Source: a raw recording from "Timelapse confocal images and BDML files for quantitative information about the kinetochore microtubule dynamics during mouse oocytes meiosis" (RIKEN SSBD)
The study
The authors film live mouse oocytes in meiosis I to study how Aurora B/C kinase and PP2A-B56 phosphatase regulate kinetochore-microtubule attachment.

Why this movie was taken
It is one of a series following kinetochores (mEGFP-CENP-C, green) and chromosomes (H2B-mCherry, red) in an experiment with the Aurora B/C inhibitor AZD1152. The archive labels every oocyte in the series as treated, but controls may be included, so this oocyte's treatment is unconfirmed; dose and time of addition are unknown. Microtubules are not labelled. Each frame is a maximum projection of 17 confocal planes 1 µm apart, so depth is lost. The field is 30 µm wide around the chromosomes (0.059 µm per pixel), not the whole oocyte. There are 181 consecutive time points in six joined segments; the interval and real times are unknown. File order was reversed so that the movie should play forwards (inferred). The field seems to be re-centred during imaging: sudden whole-field shifts are probably not chromosome movement, and chromosomes can leave the imaged volume. Contrast is fixed, without registration or bleaching correction; faint speckle is noise.

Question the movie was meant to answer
How do the positions and arrangement of kinetochores and chromosomes change over time in this oocyte during meiosis I?

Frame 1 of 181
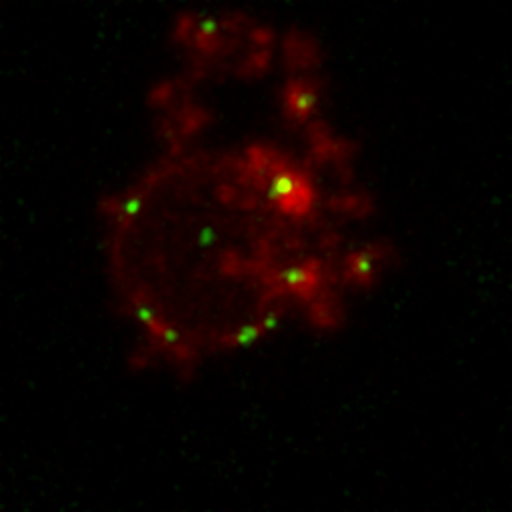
This oocyte is still in prophase I arrest, or only just leaving it, with chromatin arranged as in an intact nucleus (the germinal vesicle). H2B-mCherry outlines a thin shell about 10 µm across around a chromatin-poor sphere, most likely the nucleolus, and diffuse, uncondensed strands extend from it.

A mouse oocyte carries 20 bivalents, each a pair of homologues held together by crossovers and cohesion. CENP-C sits at the inner kinetochore, and fused sister kinetochores should eventually give about 40 units. Here I count only about a dozen foci, so centromeres are probably clustered, though some may overlap in projection or lie outside the stack. Several foci sit on the nucleolar rim, and the brightest adjoins a dense H2B mass, probably a chromocentre of pericentromeric heterochromatin. The focus inside the ring probably lies on the sphere's upper or lower surface.

Normally, after nuclear envelope breakdown, chromosomes condense, an acentrosomal spindle assembles, and the bivalents congress and biorient before homologues separate. Aurora B/C destabilises incorrect kinetochore-microtubule attachments, while PP2A-B56 opposes it. The experiment asks how inhibiting Aurora B/C changes this balance, but this oocyte's treatment is unconfirmed. No individual bivalent or spindle-like alignment is visible yet.

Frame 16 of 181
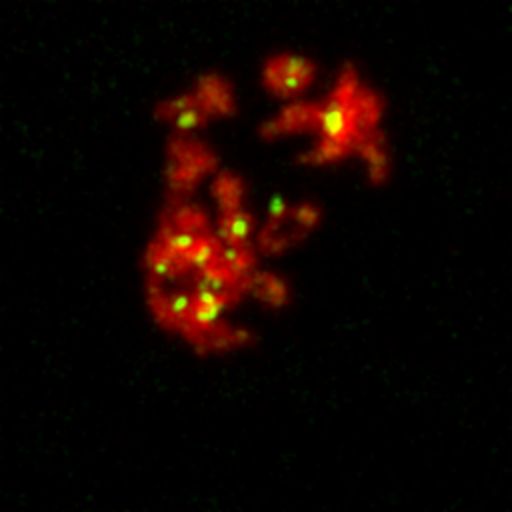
The oocyte has resumed meiosis and has probably just broken down its nuclear envelope, though the envelope is unlabelled. Little changed at first: the chromatin shell kept its roughly 10 µm diameter while centromeres moved modestly along it. By frame 13 the shell was thicker and several CENP-C foci had loosened into smaller dots, as expected if clustered centromeres were separating. Then, within a single frame (13 to 14), the shell collapsed into a compact group about 6–7 µm wide, with its kinetochores drawn inward. The nucleolus had therefore probably disassembled, removing the sphere that held this chromatin apart, and the abruptness suits a switch-like entry into M phase.

H2B has also packed into brighter, sharper-edged bodies since that step, consistent with Cdk1- and condensin-driven condensation. One group radiates arms from a bright CENP-C cluster, suggesting several bivalents still joined at a chromocentre. Chromosomes remain scattered, with no plate or bipolar order. This early step alone reveals nothing about Aurora B/C inhibition.

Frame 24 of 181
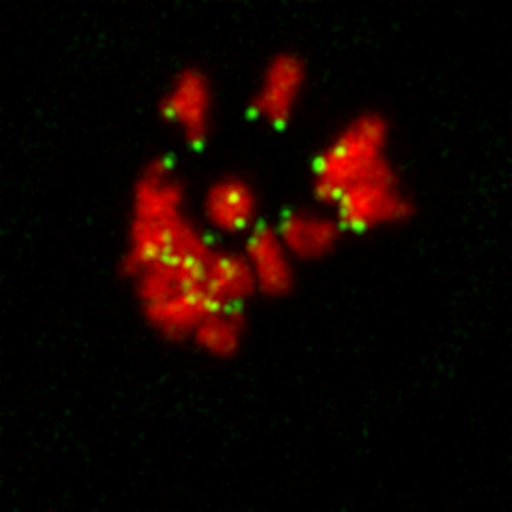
The oocyte has separated its clustered centromeres and is resolving individual bivalents, placing it in early prometaphase. The bright chromocentre cluster, still whole at frame 17, broke into several CENP-C foci by frame 19, supporting the earlier reading that several bivalents were joined there. Roughly 30 foci are now distinguishable, nearing the expected 40. H2B-labelled arms have shortened and smoothed, and one looped bivalent has largely closed its gap, consistent with continuing condensation.

Several isolated bivalents now show two kinetochores at one end, about 1.5–2.5 µm apart, probably one per homologue. Many kinetochores face a shared central space, with arms pointing outward. In other mouse oocytes, chromosomes spread around a central microtubule ball in this way, so microtubules probably engage these kinetochores laterally and push arms outward, although none are labelled here.

Homologous kinetochores facing the same side are not yet bioriented. This is normal so early, so it cannot indicate Aurora B/C inhibition.

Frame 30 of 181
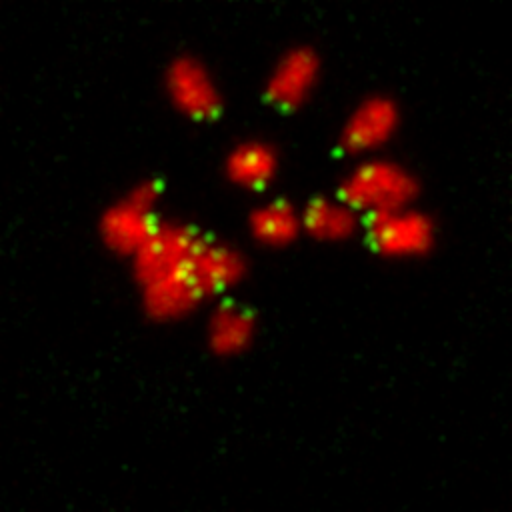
The oocyte continues to individualise its bivalents and spread them around a shared centre, without yet congressing or biorienting them. The H2B mass opposite the large cluster released one bivalent around frames 26–27, then resolved into distinct bodies. Another bivalent detached at the edge of the large cluster, which remains crowded. Some separated bodies carry more than two CENP-C foci, so bivalents still overlap there.

Isolated bivalents keep their kinetochores inward and arms outward, supporting the proposed central microtubule mass with lateral contacts and outward arm forces, possibly from chromokinesins. One elongated bivalent became nearly round, probably tilting toward the optical axis, as expected on a three-dimensional microtubule ball.

One outlying bivalent's two kinetochores progressively approached, from about 2.5 to 1.0 µm, and its neighbour's from about 1.7 to 1.1 µm. Compaction without opposing pull could explain this, as could tilting, which shortens projected distance. No isolated bivalent is clearly stretched between opposite poles; this remains uninformative about Aurora B/C.

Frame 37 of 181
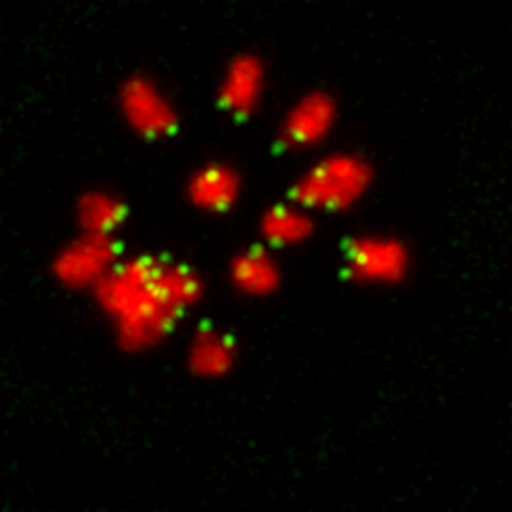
The oocyte is still in early prometaphase: it is releasing more bivalents from crowded groups, and they have neither gathered into a plate nor become stably bioriented. Near the large cluster, a protruding bivalent rounded up and became a distinct body. Its two kinetochores closed from about 2.2 to 1.0 µm, mostly by frame 33, so a pulled-out centromere may have recoiled, though tilting could look the same. Across the group, two touching chromatin masses parted. Each carries about four CENP-C foci, so each probably still holds two overlapping bivalents.

One small bivalent changed the opposite way. Its kinetochores spread steadily from about 1.0 to 1.8 µm and now sit on opposite flanks. This may be early bipolar pulling or simply rotation into view, and only persistent stretch would favour biorientation.

Most other bivalents keep their kinetochores facing inward, and the ring has not contracted. In untreated mouse oocytes, a chromosome belt forms around the early spindle; this arrangement resembles it but does not reveal Aurora B/C status.

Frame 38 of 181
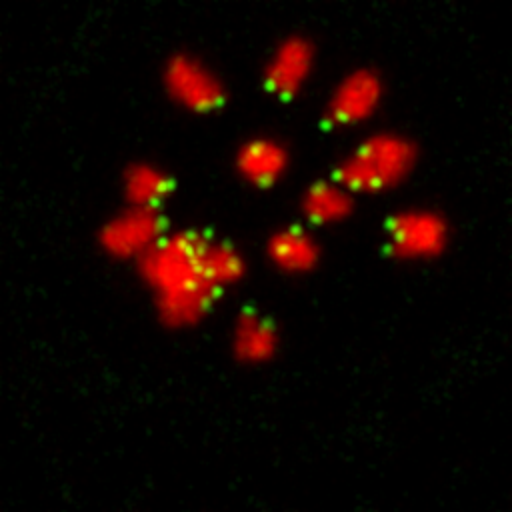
The oocyte remains in early prometaphase, with its bivalents still spread around a shared centre and no plate forming. The whole set moved together by about 3 µm, with nearly all spacings preserved and the ring still about 17 µm across. This fits field re-centring or oocyte drift, not congression, which would draw bivalents toward one another.

The small bivalent whose kinetochores had spread kept their separation at about 1.8 µm. The central round bivalent also holds its two kinetochores on opposite flanks, about 1.8–1.9 µm apart. These are candidates for early bipolar tension, but one more frame cannot exclude orientation alone.

Beside the large cluster, an elongated CENP-C signal on one bivalent now resolves into two foci about 0.5 µm apart. This could be a sister pair seen from a better angle or a neighbouring bivalent's kinetochore, so it does not establish sister separation. The arrangement still says nothing firm about Aurora B/C inhibition.

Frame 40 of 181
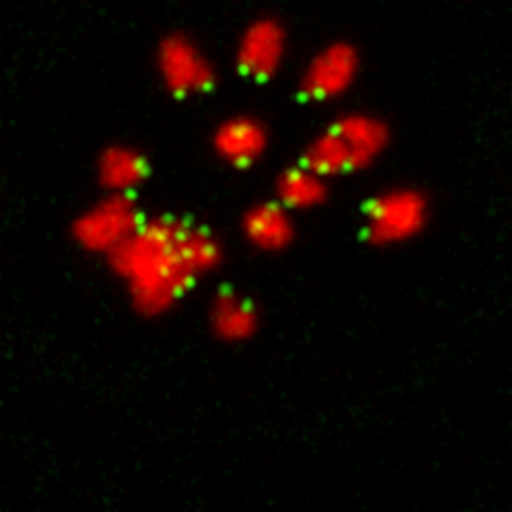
The oocyte is still in early prometaphase, and individual bivalents are changing their kinetochore spacing while the ring around the shared centre holds. The whole set drifted together by about 1.5 µm, so again this is not congression.

The outer bivalent nearest the central round one splayed its kinetochores from about 1.0 to 1.7 µm, mostly in the last step, and its inner chromatin end forked toward them. Both still face inward, so microtubules probably pull or slide the homologous centromeres apart sideways without yet biorienting them, although rotation could contribute. Above the large cluster, one CENP-C focus has moved away from its neighbours, while the adjacent bivalent's pair closed from about 1.2 to 0.7 µm. Uncoordinated changes like these suit unstable, lateral contacts.

Neither biorientation candidate stretched further: the round bivalent stays near 1.9 µm and the small one eased to about 1.6 µm, which weakens the case for sustained tension there.

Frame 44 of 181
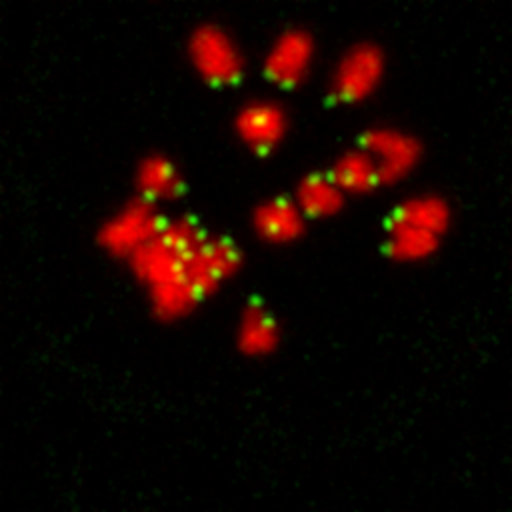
The oocyte remains in prometaphase, still individualising bivalents while their kinetochores shift independently, and the ring has not contracted into a plate. Beside the inner row, the compact body has moved clear of the curved bivalent it overlapped, exposing a C shape with CENP-C foci at its two tips, about 2.4 µm apart. In the outer mass on that side, a groove now divides the chromatin into two lobes, supporting the earlier suspicion of two bivalents there.

Kinetochore spacing rises and falls bivalent by bivalent. The splayed outer pair closed from about 1.7 to 1.2 µm over the two frames after 42, and its fork disappeared. Above the large cluster, a tight pair opened steadily from about 0.6 to 1.3 µm. Such reversibility suits transient microtubule contacts, though tilting contributes an unknown share.

The small biorientation candidate returned to about 1.9 µm, and the round one stayed near 1.8 µm. Both are still possible, but neither shows growing stretch, and Aurora B/C status remains unreadable.

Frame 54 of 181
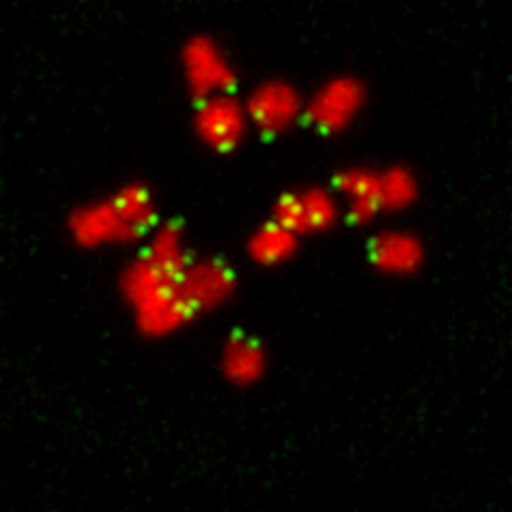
The oocyte is still in prometaphase: it keeps resolving grouped bivalents while others regroup, with no shared alignment. The grooved outer mass parted into its two lobes by frame 49. One now stands alone with two inward CENP-C foci and the other abuts the C-shaped bivalent, confirming two bivalents. The large cluster has also released a group with four foci, probably two bivalents. Meanwhile, the inner row has bunched up, making its kinetochore pairs, including the small biorientation candidate, hard to assign.

The round candidate moved outward beside an outer bivalent as its kinetochore spacing fell from about 1.8 to 1.0 µm. Tilting could contribute, but sustained bipolar tension now looks less likely. That outer neighbour's kinetochores opened from about 0.8 to 2.1 µm after frame 49, forking the chromatin between them. Divergent microtubule pulling on the homologous centromeres would explain this, yet both still face inward, so biorientation is not established. The set remains about 20 µm wide, without plate formation or an interpretable Aurora B/C effect.

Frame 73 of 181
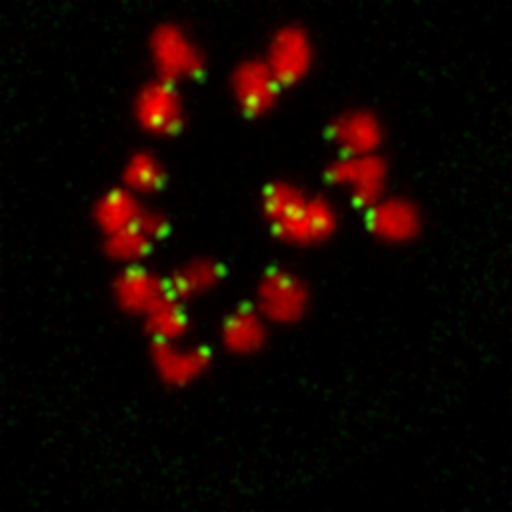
The oocyte has nearly finished individualising its bivalents and has opened them into a ring, still in prometaphase. The large cluster strung out along one side. Its dim member broke away around frames 57–60 and now lies beside the lone bivalent opposite. I count about 19–20 bivalents and close to 40 CENP-C foci, matching the full set. The inner three remain bunched.

Most kinetochores face the clear centre, with arms outward. This resembles the prometaphase belt of untreated oocytes, probably seen roughly end-on and held by unlabelled microtubules.

Kinetochore spacing still fluctuates independently. The forked outer pair closed from 2.1 to about 1.1 µm, then reopened to 1.9 µm. The lone bivalent's pair merged at a tapered chromatin tip, then separated, while a bivalent at the end of the former cluster has splayed into a U, its foci 2.8 µm apart. Transient pulling fits, but so does tilting. The round candidate now points both kinetochores inward, arguing against in-plane biorientation. Aurora B/C status remains unreadable.

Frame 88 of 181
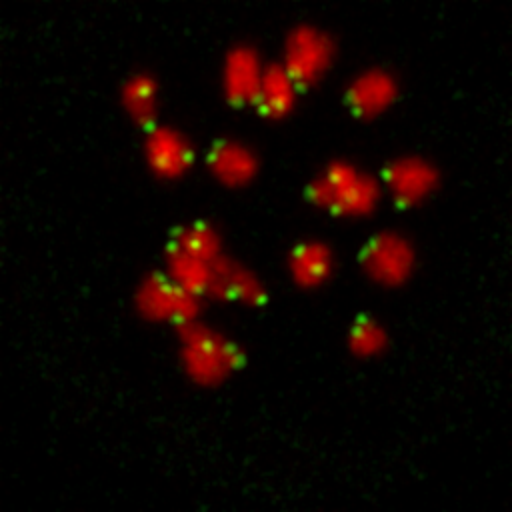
The oocyte is still in prometaphase, but its ring has loosened: bivalents are changing neighbours and entering the formerly clear centre, without forming a plate. The bunched inner trio separated step by step over frames 76–82. One of its members then moved several micrometres inward after frame 85, kinetochores leading while its neighbours shifted the other way. That suggests poleward transport along unlabelled microtubules rather than field drift, although it could be passing above or below the centre.

A second bivalent, small and dim, left the large cluster after frame 76. It slid between the lone bivalent and the dim one released earlier, passed beyond them by frame 86, and now lies alone on the far side. The lone bivalent went the other way and joined the bivalents left behind, which re-bunched. Another small bivalent passed beside its neighbour and came out elongated, its CENP-C foci about 2 µm apart along its length, a new candidate for bipolar stretch. In contrast, an outer bivalent splayed to about 2 µm through frame 85 closed to 1.2 µm.

The earlier end-on belt was therefore transient or only partly ordered. Attachments still look labile, and Aurora B/C status remains unreadable.

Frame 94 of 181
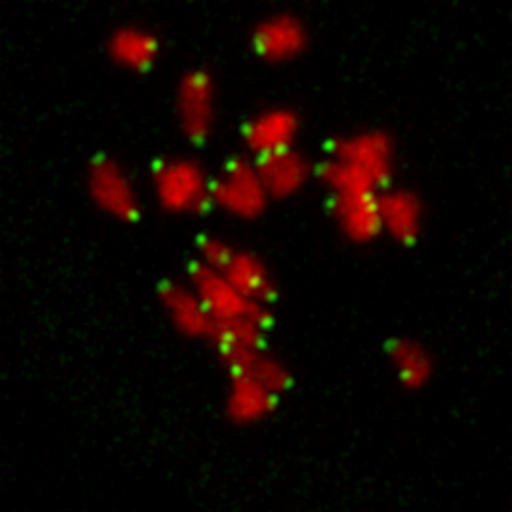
Part of the bivalent set has begun to biorient, the first convincing sign of opposed pulling in this oocyte. The crowded cluster reorganised over frames 89–92 into stretched bivalents lying roughly side by side. CENP-C foci line both flanks, with continuous H2B between them, so homologues remain joined. Pairing is uncertain in the overlap, but one thin bivalent spanned about 4–5 µm by frame 92.

Another bivalent left the cluster and stretched from about 1.3 to 3.9 µm, mostly after frame 92, nearly parallel to this array. The elongated candidate from frame 88 probably persisted, its spacing rising from about 2 to 3.5 µm. Tilting alone is unlikely to elongate chromatin and align neighbours together, so an unlabelled spindle has probably become bipolar here, with end-on attachments forming.

Elsewhere, several bivalents still keep both kinetochores on one side, and stretch axes differ, so there is only a partial plate, perhaps with incompletely focused poles. This neither identifies nor excludes Aurora B/C inhibition.

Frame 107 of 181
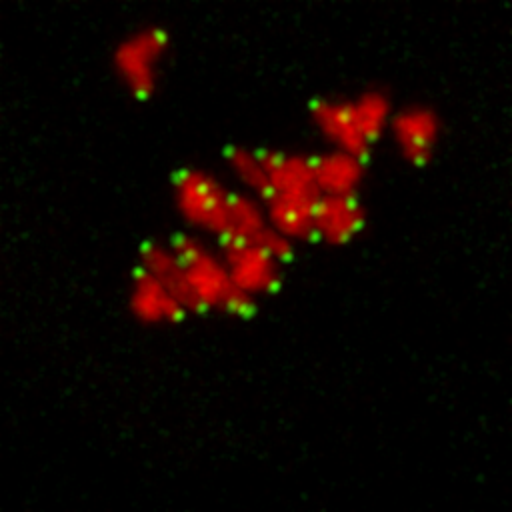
The oocyte is congressing and biorienting most of its bivalents, turning the partial plate into a broad metaphase-like band. The cluster near the former centre and the crowded group beside it became two arrays of parallel, stretched bivalents, with CENP-C foci along opposite flanks, and then closed the gap between them. The shared stretch axis strengthens the case for a bipolar, unlabelled spindle and weakens the earlier suggestion of disordered poles.

Some bivalents stretched before joining: an isolated one opened from about 3.9 to 5.4 µm by frame 98, then entered the array. Continuous H2B shows that homologues remain joined. Another moved inward over frames 103–105 with both kinetochores leading, suggesting poleward transport before biorientation, and probably merged with the band.

One outlier still has both foci on one side. Another is bent into a V, its foci about 3.6 µm apart across the common axis, so it may be pulled without proper alignment. Such latecomers do not establish Aurora B/C inhibition.

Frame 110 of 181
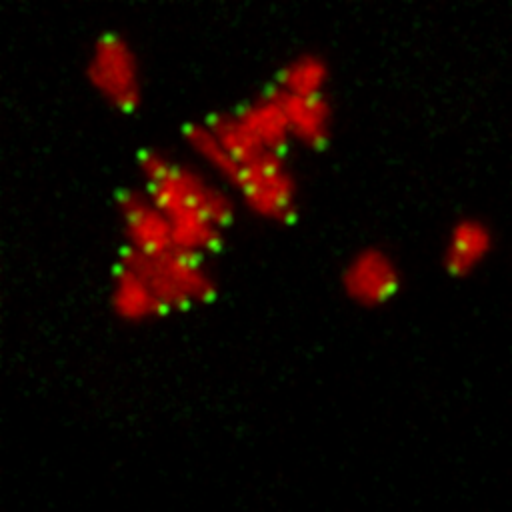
Most bivalents are now held between two poles in a metaphase-like band, but at least two are travelling toward one pole instead. A bivalent at the band's flank, which projection made look incorporated, separated by frame 108. It and the neighbouring outlier then receded steadily from the band's midline, from about 3 µm to roughly 10 and 14 µm. Both keep their CENP-C foci together on one side, facing mostly away from the band, and the band's own drift cannot account for the widening distance. Probably both homologues are attached to the same pole, and kinetochore microtubules or motors are drawing them there.

On the opposite side, the bent bivalent straightened. Its foci spread from about 3.3 µm at frame 108 to 4.2 µm and swung closer to the common axis, suggesting emerging bipolar tension, though it remains far from the plate.

The band tightened at one end, but a narrow gap persists beside a thin bivalent stretched about 5 µm. Uncorrected attachments would fit Aurora B/C inhibition, but untreated oocytes also make such errors.

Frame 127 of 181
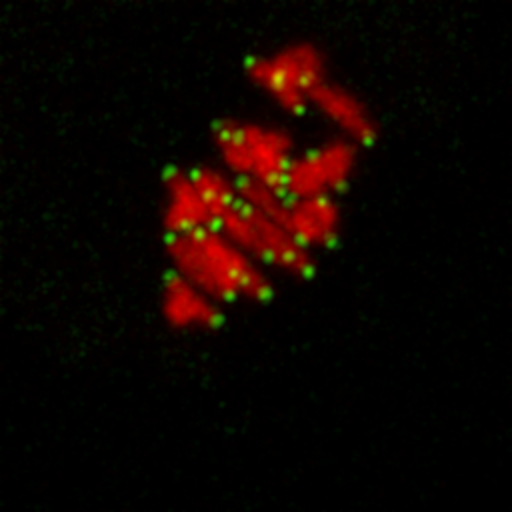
The oocyte is recovering its misattached bivalents, but only one of the two pole-bound ones has clearly bioriented, so its broad, uneven metaphase band is still incomplete. The straightened latecomer reached the band by about frame 113. The two pole-bound bivalents stayed about 12–17 µm out through frame 117. Meanwhile each turned its paired kinetochores from facing outward to facing the band, one by frame 112 and the other over frames 114–118, probably having passed or circled an unlabelled pole.

One then changed quickly: its CENP-C foci lay about 3.1 µm apart at frame 120, 3.6 at 121 and 5.3 by 124, drawing its chromatin into a thin arc that joined the band's end. One homologue probably gained attachments to the opposite pole. The other, still one-sided at frame 124, then ran inward: it overlaps the near end of that arc at frame 126 and the far end at 127. It may be sliding past the band rather than biorienting there, since its kinetochores cannot be assigned in the overlap.

Attachments were therefore still correctable. This argues against complete loss of error correction but cannot establish Aurora B/C activity. Gaps and staggered kinetochores persist, and continuous H2B shows no homologue separation.

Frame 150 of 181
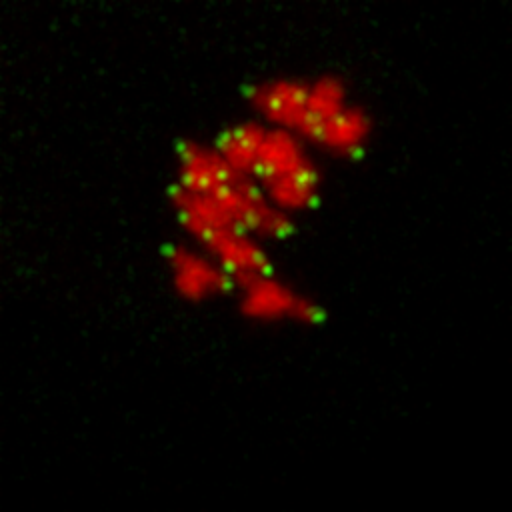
The oocyte is holding most bivalents under bipolar tension, but one bivalent keeps changing sides, so its metaphase band is not stable. The second misattached bivalent slid past the band's end and by frame 128 stood about 7 µm out on the opposite side, reaching nearly 9 µm at frame 129 with both kinetochores still facing the band. It then turned back: it skirted the band's end over frames 133–135 and by frames 136–139 lay 7–9 µm out on the side it had first come from.

The overlaps at the band's end leave some doubt that this is one bivalent throughout, but each time one outlier merges and one emerges. Such crossings would fit release from one pole and capture by the other. During the last excursion its CENP-C foci spread from about 1 to 3 µm along the spindle axis, suggesting newly gained biorientation, and it returned and merged with the band by frame 150.

Meanwhile, from about frame 135, a bivalent near the band's opposite end shifted toward one pole, its chromatin tapering toward a bright leading focus, probably from unbalanced poleward pull; it is still displaced. Homologues remain joined, and Aurora B/C status stays unresolved.

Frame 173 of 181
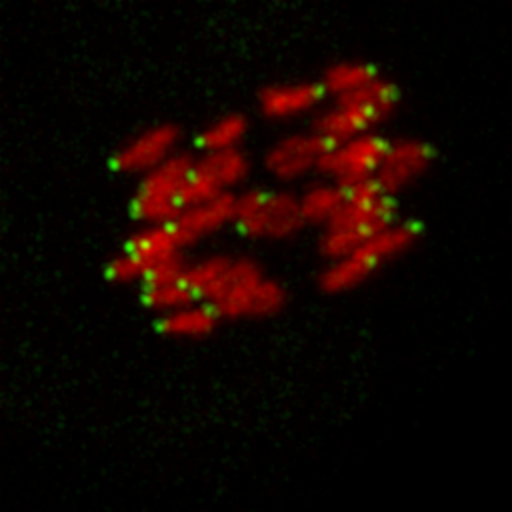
The oocyte has entered anaphase I: homologous chromosomes have parted and are moving toward opposite poles. Through frames 150–169 the band closed its gap and straightened as its axis rotated, but it stayed ragged. At frame 172 it was still one mass, with three bivalents bulging from its flanks and its two rows of CENP-C foci averaging under 6 µm apart. One frame later it had split into two roughly equal sets (20 and 18 resolved foci) averaging 13 µm apart, so cohesion was lost nearly synchronously. CENP-C foci lead and slender H2B arms trail inward, as expected for poleward pulling.

Separase has probably cleaved arm cohesin, while shugoshin-PP2A normally protects the centromeric cohesin that keeps sisters together. Most chromosomes indeed show one leading focus or a close pair.

Dimmer chromatin lags midway, with two foci about 2.2 µm apart facing one set. It could be two slow homologues overlapping, or an unseparated bivalent attached to one pole. The oocyte checkpoint responds only weakly to a few misaligned chromosomes even without inhibitor [PMC3898714], so anaphase from an imperfect band leaves Aurora B/C status unresolved.

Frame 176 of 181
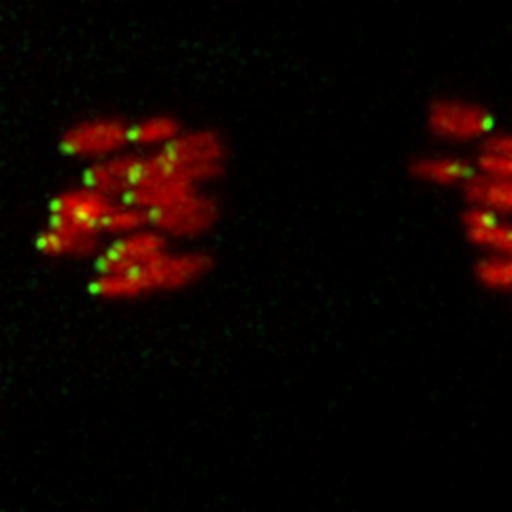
The oocyte is carrying the separated homologues further apart in anaphase I, and the laggards are following. One chromosome pair on matching flanks shows the pace: its leading CENP-C foci were about 8 µm apart at frame 173, roughly 15 µm at 174, 17 µm at 175 and 21 µm at 176. Poleward pulling probably combines with anaphase B spindle elongation, although poles are unlabelled and the axis also turned.

The dim midway chromatin appears to have gone to the set its foci faced, reaching its inner edge by frame 174 and blending in by 176. No partner visibly crossed to the other side, so two homologues may have co-segregated, but overlap leaves a single homologue with split sister kinetochores possible. The opposite set has its own trailing chromosome, whose CENP-C signal now resolves into two foci about 0.9 µm apart, perhaps sisters.

An H2B-free gap of about 11 µm shows no chromatin bridge. Much of one set has left the field, so segregation accuracy and Aurora B/C status remain unresolved.

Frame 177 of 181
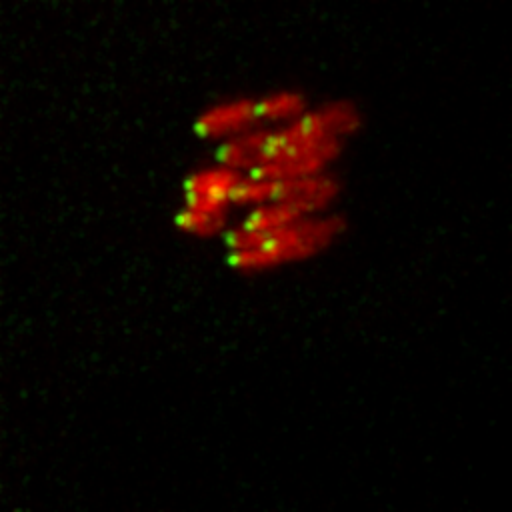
The oocyte is still in anaphase I, and the homologue set still in view is travelling as a coherent unit rather than changing its organisation. This set moved about 8 µm toward the former midzone with its spacings largely preserved. That is opposite to poleward motion, so field re-centring probably explains it. The same shift accounts for the sister set leaving the field, so pole-to-pole separation can no longer be measured.

Within the set, CENP-C foci still lead and H2B arms trail, so poleward force at the kinetochores probably continues. A few rearward kinetochores, including one behind the brightest chromatin, closed on the leading ones by about 0.4–1 µm, perhaps catching up, but the slight rotation of the set could contribute. Another stays about 7 µm behind the front, so the set remains staggered. One close pair of foci holds at about 0.6 µm, compatible with sisters still joined. No H2B strand trails behind, but segregation accuracy and Aurora B/C status remain unresolved.

